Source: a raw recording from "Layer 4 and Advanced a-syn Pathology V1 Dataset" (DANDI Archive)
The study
Alpha-synuclein preformed fibrils, which seed Lewy-like aggregates, were injected into mouse primary visual cortex (V1). Neuronal calcium was then imaged in vivo to follow activity in layer 4 (3-6 months after injection) and, in other mice, at an advanced stage of pathology.

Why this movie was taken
It is one of many recordings in the collection, not chosen for its content. Live Scnn1a-Cre:GCaMP8s mouse 1001, V1, 5 months after injection; the file does not say whether it received fibrils or was a control. Two-photon imaging of GCaMP8s, targeted mainly to layer 4 excitatory neurons; it brightens when they fire and does not label aggregates. The run is labelled DG, read as drifting gratings; stimulus times are not stored. Left: fluorescence, fixed contrast. Right: same field, dF/F above each pixel's 30th percentile in this clip, 0% (black) to +77% (white); fine speckle is noise, embossed edges are tissue motion. Excerpt of raw frames 537-1136 of 1500 (10 Hz), 4 averaged per frame: 150 frames, 0.4 s apart, 0-59.6 s. Frames were rigidly aligned and smoothed; bleaching was not corrected. Scale not recorded; the view may be rotated or mirrored.

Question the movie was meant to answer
Which labelled cells, if any, change in calcium signal during a visual stimulation run, when, where, and how much do they change together?

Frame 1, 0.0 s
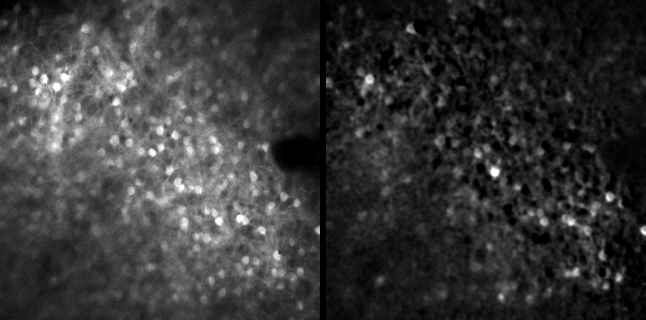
The labelled cells are mainly layer 4 excitatory neurons of mouse V1, which receive visual input from the thalamus and pass it on within the cortex. When one fires, calcium enters through voltage-gated channels and GCaMP8s brightens, so each soma reports recent spiking. Their somata and a haze of fine processes, the neuropil, form a band crossing the field, probably where the imaging plane meets the densest expression. The dark gap at its edge is probably a blood vessel, which holds no indicator. In mouse V1, neighbouring neurons often prefer different orientations, so gratings usually recruit scattered cells, while running or arousal can raise many together. The run tests which pattern appears here; because treatment is unknown and aggregates are unlabelled, it cannot by itself show an effect of alpha-synuclein.

At this moment activity is sparse. A handful of separated somata stand well above their own baselines, the strongest in mid-band, while many neighbours sit at or below theirs and the neuropil is only weakly raised. Several cells with bright raw fluorescence show little dF/F, so their brightness more likely reflects expression or resting calcium than current firing. Whether a grating is on the screen cannot be told.

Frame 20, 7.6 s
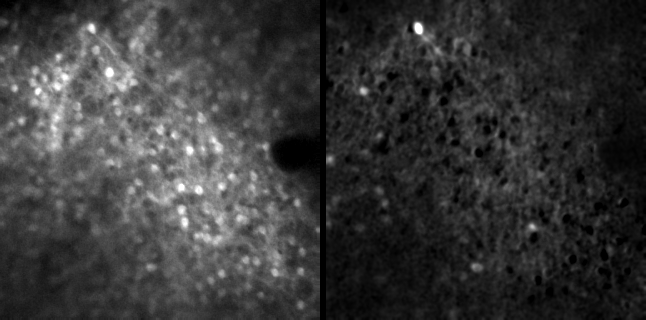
One neuron at the edge of the band probably fires strongly at the end of this interval. After a weaker rise at 6.8 s, its soma jumps beyond the +77% display limit between 7.2 and 7.6 s, and a thin process running from it brightens too, consistent with calcium entering a neurite (probably a dendrite) during spiking. Another soma nearby peaks at 5.2 s, holds about half of that through 6.8 s and is weak by 7.2 s, so these cells peak at different times rather than as a group.

The mid-band somata that led at 0.0 s fade unevenly, drop at 4.8 s and are near baseline by 6.8 s. Somatic detail loses contrast at 4.8 and 6.8 s and the early arrangement of visible somata does not return, so the brain probably also shifted in depth, perhaps with the animal's movement.

The neuropil rise at 5.2 s, nearly 20%, needs a separate explanation. The dark soma-sized spots mark cells that brighten less than their surroundings, few falling below baseline, and tissue outside the band brightens about as much. Shared synaptic input or a general brightness change could do this.

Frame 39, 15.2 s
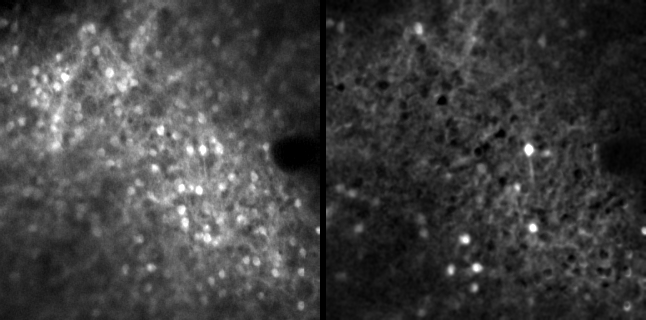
Small groups of layer 4 neurons fire at different times rather than as one population. One mid-band soma brightens strongly by 8.0 s and its immediate neighbour follows at 8.4 s. The first stays at the display limit until about 12.4 s, while the second dips and peaks again near 11.4 s; both are much weaker by 14.0 s. GCaMP8s signals usually fall within about a second after a brief burst, so these plateaus probably reflect repeated firing. The band-edge neuron is strongest at 8.4 s and fades from about 9 s.

At 15.2 s a different mid-band neuron lights up with a thin process, probably a dendrite, after a loose cluster of somata has brightened below the band from about 13 s. Two cells active at 8.8 s are strong again, so they may share a recurring drive, from a grating or from arousal.

The neuropil rises about 25% at both 8.4 and 14.8 s, each time with many dark soma-sized spots. Most cells at those spots brighten too, only less than their surroundings, and tissue outside the band brightens as well. The spots therefore do not show that cells left focus; neuropil activity over weakly active somata, or a general brightness change, fits. At 12.0 s the whole field dips for a single frame, outside the band too, which favours some general change.

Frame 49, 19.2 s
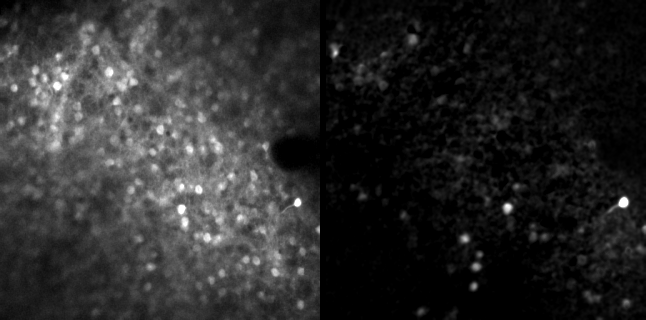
Layer 4 firing passes from one small set of neurons to another. The mid-band cell with the bright process dims from 16.4 s and is near baseline by 18.8 s, while another soma nearer the vessel side peaks at 16.4 s. Three close neighbours then peak in staggered order: the first, one of the pair active at 8.8 s, is at the display limit from 16.8 s and weak by 18.8 s; the second reaches the limit at 17.6 s and stays bright; and the third is brief, at 18.0 s. They may share input but differ in tuning or spiking threshold; this need not be one exciting the next.

Beside the vessel, a neuron jumps beyond the display limit between 18.0 and 18.4 s, its neurite brightening too. It stays bright at 19.2 s although the surrounding neuropil has dropped, so a burst is more likely than a focus change. Part of the cluster below the band stays active throughout, probably through repeated spiking.

The neuropil falls by 17.2 s, rebounds to about 14% at 18.4 s, then falls again. Embossing and a loss of somatic contrast at 18.8 s show tissue motion there, which again mixes with any shared synaptic drive.

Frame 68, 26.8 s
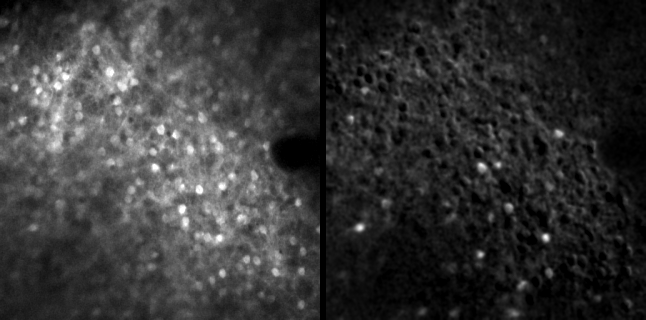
Layer 4 activity narrows to very few neurons during a field-wide lull. From 19.6 to 24.4 s the neuropil stays mostly below baseline, outside the band as well, so a general fall in brightness may deepen real quiet. The vessel-side neuron stays at the display limit until 20.8 s and then drops to a weak signal by about 22 s, its neurite signal lost by 21.6 s, as expected when spiking slows or stops and calcium is cleared. Meanwhile a neuron toward the lower edge of the band, only faintly raised at 19.2 s, jumps at 20.4 s, reaches the limit by 21.6 s and stays there through 26.4 s. This plateau of nearly five seconds persists when the neuropil is lowest, so sustained or repeated spiking is likely. A preferred grating could drive it, but so could ongoing activity.

At 26.4 s the neuropil rises about 16% with dark soma-sized spots, tissue outside the band rising equally, and at 26.8 s it is already falling, with embossing from tissue motion. Two mid-band neighbours, a cell near the vessel and one below the band are bright at 26.8 s, but they did not start together: one mid-band cell and the near-vessel cell were raised from 24.8 s, and the cell below the band climbed only at 26.4-26.8 s.

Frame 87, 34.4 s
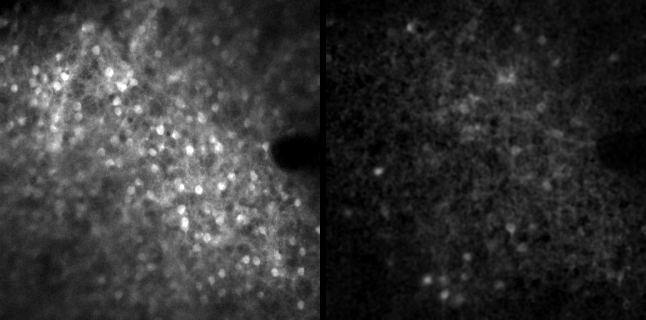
Layer 4 alternates between firing in single cells and brief field-wide changes in brightness. At 27.2 s the neuropil drops below baseline, yet several of the cells bright at 26.8 s remain raised, so their firing was probably real. One mid-band neuron strengthens again at 28.0 s and fades to near baseline by 30.4 s; the others dim sooner. A neuron at the far lower end of the band exceeds the display limit at 29.2 s and is weak by 30.4 s, fitting a short burst, though embossing shows the tissue moved then.

At 32.0 s the band is almost silent except for scattered somata, including one outside it that stays raised through 34.4 s, probably by repeated spiking. The neuropil then rises for a single frame at 33.2 s, by about 17%, with largely the same somata in focus. Stable somata and tissue outside the band brighten by a similar amount, so a general brightness change is as plausible as shared synaptic input from a grating or arousal. The rise is gone by 33.6 s; a weaker one follows at 34.4 s, as a small group below the band, building since 33.2 s, becomes stronger.

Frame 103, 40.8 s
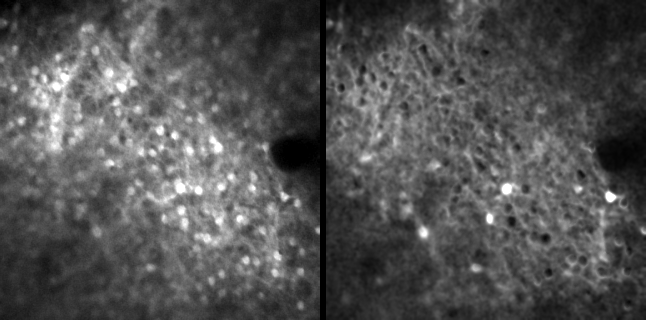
Layer 4 goes from a short field-wide rise to near-silence, and then to a larger rise in which a few cells fire. The soma outside the band stays bright through 36.4 s, while several mid-band cells brighten only briefly around 35.6 s. At 36.4 s the neuropil rises about 19%, but stable somata (17%) and tissue outside the band (20%) rise almost equally, so a general brightness change is at least as likely as synaptic input. At 36.8 s a neuron beside the vessel exceeds the display limit with processes visible around it; it is still strong at 37.2 s, when almost everything else is at or below baseline, which favours real firing.

A milder field-wide rise passes at 38.4 s, with a mid-band cell briefly bright; otherwise somata are mostly weak until 39.6 s. At 40.8 s the neuropil jumps about 30%, inside and outside the band, with many dark soma-sized spots. Cells at those spots brighten too, only less, so they have not simply left focus. Neuropil activity over weakly active somata, or a general change with slight motion, could do this. Four somata reach the display limit. Three were already rising at 40.4 s, when the neuropil was at baseline, so they probably really fired; the one beside the vessel jumps only with the surge.

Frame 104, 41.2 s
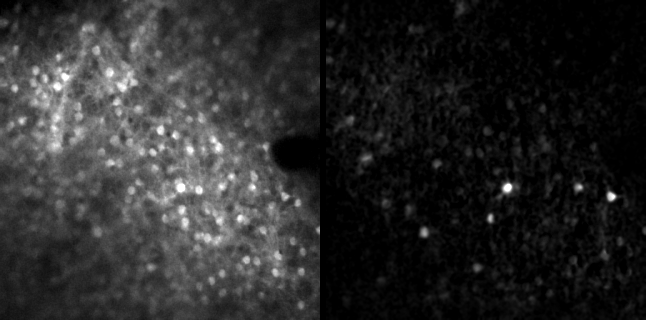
Several layer 4 neurons really were active together beneath the apparent field-wide surge. Within 0.4 s the neuropil falls from about 30% above baseline to near baseline, inside and outside the band. The dark soma-sized spots disappear because their surroundings fall further than they do, not because those cells recover: they too dim. A depth shift is therefore not needed to explain the spots, though slight motion may contribute. Either fading neuropil calcium or a general brightness change could end the surge so quickly.

The four somata that reached the display limit stay raised. The mid-band cell and the one beside the vessel remain at or near the limit, and the former keeps a faint stub of signal beside it, possibly a proximal dendrite. Its close neighbour and the cell below the band dim to about 50%, still well above baseline, so the surge probably inflated their peaks. Three of the four were rising before the surge, which strengthens the case for overlapping firing; a shared grating or arousal input remains a guess.

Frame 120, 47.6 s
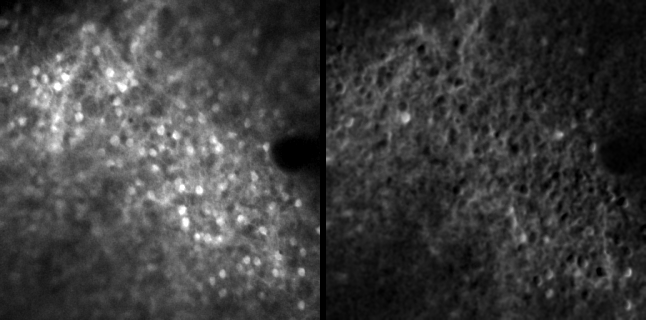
Layer 4 firing passes to a new, scattered set of neurons. The overlapping group noted at 41.2 s comes apart: the vessel-side cell is weak by 42.0-42.4 s, whereas the mid-band cell fades more slowly and is lost by 44.4 s. This staggered decline suggests that their spiking stopped at different times.

Embossing and a loss of somatic contrast at 43.2-43.6 s show the tissue moving. A soma outside the band then switches on between 43.6 and 44.0 s and stays strong through 45.6 s, standing out at 44.4-45.2 s when the neuropil is below baseline; it is faint by 47.6 s. A lower-band neuron, the one with the long plateau near 24 s, peaks at 45.6 s with nearby cells and is still raised at 46.4 s. An upper-band neuron is raised at 43.6-44.0 s, is weak in the lull, and is raised again from 45.6 to 47.6 s through swings in neuropil, so repeated spiking is likely.

The neuropil surges at 45.6 and 47.6 s, by about 16-17%, bring dark soma-sized spots, but most cells there brighten slightly rather than dim, and tissue outside the band rises equally. Neuropil activity or a general brightness change, with some motion, fits better than a depth shift alone. The process visible at 47.6 s could be either active or newly in focus.

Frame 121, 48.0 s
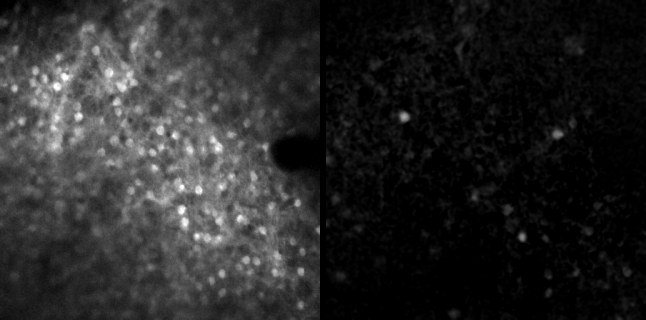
A few layer 4 neurons are really firing beneath another brief field-wide surge. Between 47.6 and 48.0 s the neuropil drops to about baseline, outside the band as well. The dark soma-sized spots disappear mainly because their surroundings fall further than they do, so a return from a depth shift need not be assumed; fading neuropil activity or a general brightness change could do the same, with slight motion.

The upper-band neuron keeps a strong, rounded signal at about 48% and loses the dark spot that bordered it. It has now stayed raised since 45.6 s, which supports repeated spiking. A soma on the vessel side of the band and another in its lower half also stay raised, with weaker signal in a cell next to the latter. Their firing overlaps, but the surge hides whether it began together.

The processes seen at 47.6 s vanish while these somata persist, so they either passed through focus or carried a short-lived signal of their own.

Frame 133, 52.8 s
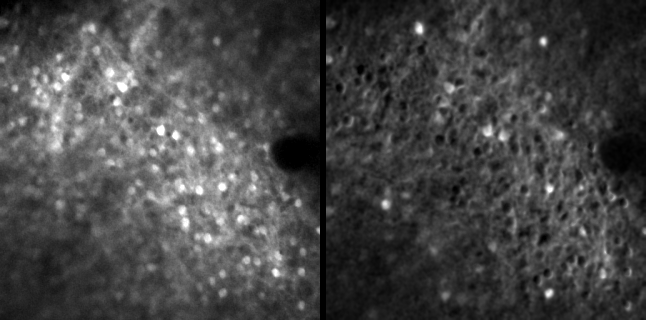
Layer 4 goes from near-silence to firing in a scattered group of neurons before another field-wide surge. By 48.8 s the strongest cells of 48.0 s have dimmed, another upper-to-mid-band soma having flashed briefly at 48.4 s, and only weak somata remain through 50.4 s. Tissue outside the band darkens too, so a general brightness change may deepen this lull.

Between 50.8 and 51.2 s several widely separated somata, at the upper and far lower ends of the band and outside it, become strongly raised. The same somata remain in raw focus, and the neuropil rises only about 10%. This is among the more secure cases of overlapping recruitment here, plausibly through shared grating or arousal input. Three stay strong through 52.8 s, suggesting continued spiking, while a mid-band neuron brightens strongly only at 52.0 s and its neighbour strengthens after it.

At 52.8 s the neuropil surges about 22%, outside the band too, with dark soma-sized spots and embossing. Most cells at the spots brighten, only less than their surroundings, so the surge is not simply a loss of focus. It probably inflates the late brightening of the neighbour and of a lower-band cell. If the animal moved, arousal could link the recruitment to the surge, but that is a guess.

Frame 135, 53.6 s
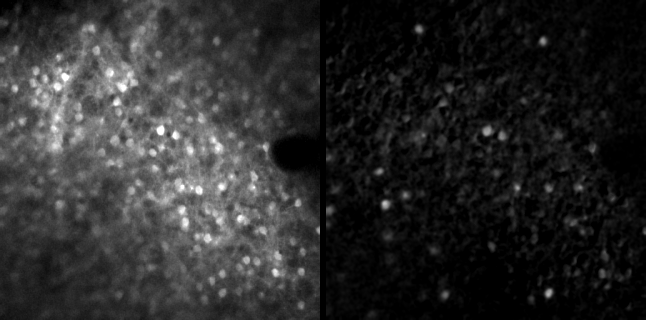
A scattered set of layer 4 neurons keeps a raised calcium signal as the field-wide surge subsides. The neuropil falls steeply by 53.2 s and is near baseline by 53.6 s, outside the band as well, while the dark soma-sized spots mostly disappear. Here those cells brighten slightly at 53.2 s as their surroundings dim, with embossing, so a small return of the tissue probably adds to a fall in neuropil signal or in general brightness.

The mid-band pair stays clearly raised throughout, though dimming by 53.6 s, so the late brightening of the second cell includes real firing. The lower-band cell instead drops by about half within 0.4-0.8 s, so its peak was either inflated by the surge or a short burst.

Of the widely separated cells recruited by 51.2 s, those outside the band are still raised and the far lower one is still bright, whereas the upper ones fade more. A second soma outside the band actually peaks at 53.2 s, and another near it is rising by 53.6 s, so recruitment continues cell by cell, overlapping but not in step.

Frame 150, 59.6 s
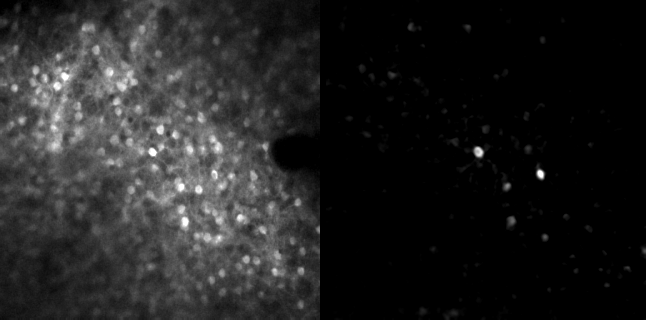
Layer 4 firing passes through single neurons and ends with two strong responses in a quiet network. The mid-band pair fades from 54.4 s. A far lower-band neuron is strong at 55.2-55.6 s, and by 55.6 s the mid-band neuron that led at 40.8 s is bright again, with branching processes, probably dendrites. It is still bright at 56.8 s, when the neuropil rises slightly with embossing typical of tissue motion, but faint by 57.6 s.

At 57.6 s the whole field is at or below baseline, possibly deepened by a general brightness change. The lower-band neuron that held a plateau near 24 s stays strong from 56.8 through 58.8 s, so repeated spiking is likelier than focus, and it is weaker by 59.6 s.

A last surge at 58.8 s raises the neuropil about 14%, with embossing and dark soma-sized spots. Just after it, at 59.6 s, a neuron toward the vessel, climbing since 58.8 s, exceeds the display limit, and a mid-band neuron jumps from about 30% to 70%. Thin processes brighten around the latter while the neuropil is below baseline, which favours real bursts.

Over the clip, the secure activity is mostly scattered and staggered, with brief overlaps and some cells firing repeatedly. The field-wide surges include tissue outside the band, and motion explains only part of them. Without stimulus times, tuning remains untested.

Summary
Layer 4 excitatory neurons of V1 receive thalamic visual input and pass it on within the cortex; calcium entering as they spike brightens GCaMP8s. Here they fired mostly as scattered cells taking turns. Two mid-band neighbours became active at 8.0-8.4 s and faded by 14.0 s, three others peaked in staggered order from 16.8 s, and a vessel-side neuron rose sharply between 18.0 and 18.4 s, then faded by about 22 s. A lower-band neuron held the display limit from 21.6 to 26.4 s, suggesting repeated spiking, and fired again near 45.6 and 57 s. One of the mid-band pair returned at 40.8 and 55.6 s. Overlap was brief: several cells remained raised after the 40.8 s surge, and separated cells were recruited together at 50.8-51.2 s. Two neurons ended strongly active in a quiet field at 59.6 s.

Field-wide surges, including those at 8.4, 14.8, 26.4, 40.8, 47.6 and 52.8 s, raised the neuropil by about 15-30%, and tissue outside the band comparably. Their dark soma-sized spots were mostly cells brightening less than their surroundings, so neuropil activity, a general brightness change or both explain them better than depth shifts alone. In other work, neuropil signals in mouse V1 are coherent over at least 200 µm [PMC5519560] and strong with this indicator family [PMC10060165]. The rise at 36.4 s was almost equal in somata, neuropil and outside tissue, as a general brightness change would be. Real tissue motion is clearest at 4.8, 6.8, 18.8 and 43.6 s.

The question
Partly answered. Individual layer 4 neurons clearly change: at 19.2 s the vessel-side cell, and at 59.6 s one of two active cells, exceed +77% while the neuropil is low; the other reaches about 70%. True peaks above the limit are unknown because the display clips. Most secure responses are staggered; limited co-activity is best supported at 40.4-41.2 and 50.8-52.8 s. Most of what the cells share is the field-wide signal: the typical correlation between two somata is about 0.55, and about 0.19 once surrounding neuropil is subtracted, part of which reflects slow tissue drift. A spontaneous run from the same mouse has comparable field-wide swings (-12 to +25%, here -12 to +32%), so gratings need not cause them. Without stimulus times or treatment, the movie cannot show visual responses, tuning or an effect of alpha-synuclein.

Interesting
1. Some neurites brighten with their somata, at 7.6, 15.2, 18.4-20.4, 36.8, 55.6 and 59.6 s. This could reflect spikes invading proximal dendrites, though indicator in those processes may simply be easier to see in these cells. I am fairly confident of the signal when the field is quiet, as at 59.6 s, less so of its cause. Faster imaging of soma and dendrite, with motion-matched controls, would test it.

2. Cells begin to rise before two of the larger surges: three by 40.4 s, before 40.8 s, and a separated group by 51.2 s, before 52.8 s. Arousal might recruit cells and then neuropil or movement, but two sequences could be chance; confidence is low. Running, pupil and stimulus records, with volumetric imaging, could separate these causes.

3. Some neurons sustain signals for seconds while neighbours stay quiet, including the lower-band cell from 21.6 to 26.4 s and one outside the band from 31.2 to 36.4 s. This could mean selective visual drive, ongoing activity or altered excitability. I am fairly confident of persistence, but not of cause. Repeated gratings and blank periods, spike recordings and later aggregate staining in fibril and control mice would help.

